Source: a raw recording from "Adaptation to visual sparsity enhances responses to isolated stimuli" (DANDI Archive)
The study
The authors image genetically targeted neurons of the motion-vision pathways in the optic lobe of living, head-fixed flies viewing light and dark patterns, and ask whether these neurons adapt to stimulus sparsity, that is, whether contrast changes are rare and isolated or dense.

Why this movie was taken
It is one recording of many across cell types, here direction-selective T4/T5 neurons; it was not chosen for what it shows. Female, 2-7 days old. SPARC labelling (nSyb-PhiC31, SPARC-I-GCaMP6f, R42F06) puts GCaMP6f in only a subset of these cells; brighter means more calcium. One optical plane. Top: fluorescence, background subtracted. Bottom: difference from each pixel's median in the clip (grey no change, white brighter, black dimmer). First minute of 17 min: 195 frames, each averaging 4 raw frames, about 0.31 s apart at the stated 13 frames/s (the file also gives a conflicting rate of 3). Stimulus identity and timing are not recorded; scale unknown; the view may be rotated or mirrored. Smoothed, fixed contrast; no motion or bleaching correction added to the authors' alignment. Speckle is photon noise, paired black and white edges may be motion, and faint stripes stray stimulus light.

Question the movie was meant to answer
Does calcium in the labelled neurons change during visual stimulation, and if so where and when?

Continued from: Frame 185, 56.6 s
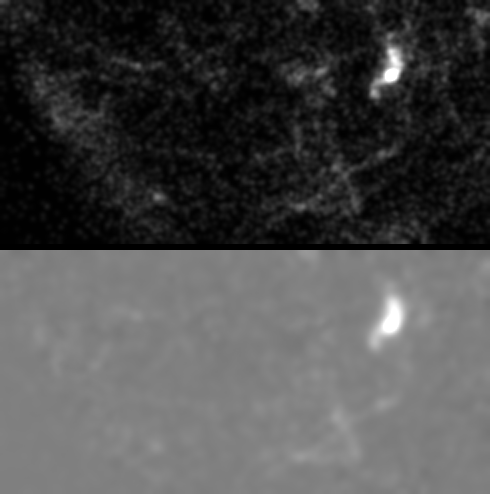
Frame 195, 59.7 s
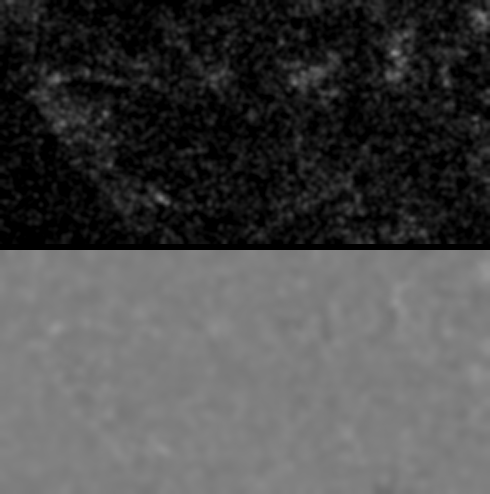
The strongly driven hook-ended T4/T5 arbor has cleared its calcium, and the labelled population ends the clip near rest. Calcium stayed high there through 57.5 s, over a second after onset, then fell to a modest level by 58.8 s and almost to its median by 59.7 s. Sustained or repeated drive followed by clearance fits this better than one very brief input.

The forked processes strengthened until about 57.2–57.5 s. One thin branch curves up toward the arbor and was clearest at 57.2–57.5 s, which makes a shared cell more plausible, though no join is visible. The other two limbs were still raised at 58.2 s, after that branch had nearly vanished, so they may belong to a neighbour.

A tissue-edge spot I had dismissed as too faint stayed raised from 57.2 to 59.1 s, peaking near 58.2 s, and another at the far border rose by about 57 s. A very faint line runs from the edge spot toward the horizontal limb, and the spot and both limbs also rose together near 9–10 s, so they may be parts of one cell. Shared input could also explain the overlap, and without stimulus timing, spontaneous activity remains possible.

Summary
T4/T5 neurons report local motion: preferred-direction motion depolarises a cell, calcium enters, and GCaMP6f brightens. In this minute the labelled neurites were mostly near rest, and activity came as brief, local calcium rises that moved between arbors.

- Central varicose cluster: it surged near 12.9, 24.3–24.6 and 34.2 s, falling largely within about a second of each peak. A neighbouring chain fired at 24.3 s. A curved neurite that lit up strongly with the first surge stayed dark in the second and was faint in the third.
- Hook-ended varicose arbor: it surged near 0.6, 8.0, 28.9, 31.7 and 56.3–57.5 s, with nearly the same outline each time. The upper part of the same site was active alone at 10.2 and 47.4 s, so two cells or compartments probably overlap there.
- Straight neurites: several rose in turn from 25 to 33 s. One of them was active at 27.7 and 29.5 s and again near 51 s.
- Tissue edge: the neuropil, thin neurite and bent process rose together at about 9, 33.5 and 48.7 s.
- Plane's border: one spot flared at 25.8 s and another at 37.2 s, and an arbor at 45.5 s.

Quiet spells (about 15–19, 40–45 and 53–56 s) kept the resting glow. Clearance repeatedly restored low calcium, and several arbors responded again.

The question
Partly. Calcium clearly changes in the labelled neurons, and the movie shows where and when. The central cluster is intensely bright at 24.0 s, several separate neurites are raised at 32.9 s, and almost none are at 44.0 or 59.7 s. The strongest rises occur in arbors already faintly visible at rest, and the image hardly moves, so they are very unlikely to be focus artefacts; weaker changes in thin processes are less secure.

The movie cannot show that stimulation caused these changes. Separated sites started within a frame or two of each other at 8.0 and 25.5–25.8 s, which hints at shared input, but stimulus identity and timing are missing, so visual and spontaneous activity cannot be separated. It therefore also says nothing about direction selectivity, adaptation to sparsity, or whether a given cell is T4 or T5.

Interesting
1. The central cluster's large surges were about 11.5 and 10 s apart, with no comparable fourth surge. This could reflect a repeated stimulus, later changed, or chance. Confidence is low with three events. Test it by aligning all 17 minutes to the stimulus log and comparing with recordings in darkness.

2. The edge neuropil, thin neurite and bent process rose together three times, in nearly the same pattern. They may be one cell. What became active next differed: the cluster and one curved neurite after 33 s, but a different curved neurite after 48 s, so no fixed sequence is shown. I am fairly sure of the grouping and unsure whether it is one cell or shared input. Test with single-cell tracing in a volume, receptive-field mapping and reversed motion.

3. Response duration varied even within one arbor. The cluster surged within one or two frames at 12.6 and 34 s but climbed for over a second before 24.3 s. Calcium also stayed high for over a second in the border arbor and in the last hook-ended surge. Longer drive fits the variation within one cell best; calcium load and clearance may add to differences between cells. Confidence is moderate, because saturated display hides peak shapes. Test with raw intensities, identical brief stimuli and voltage imaging.

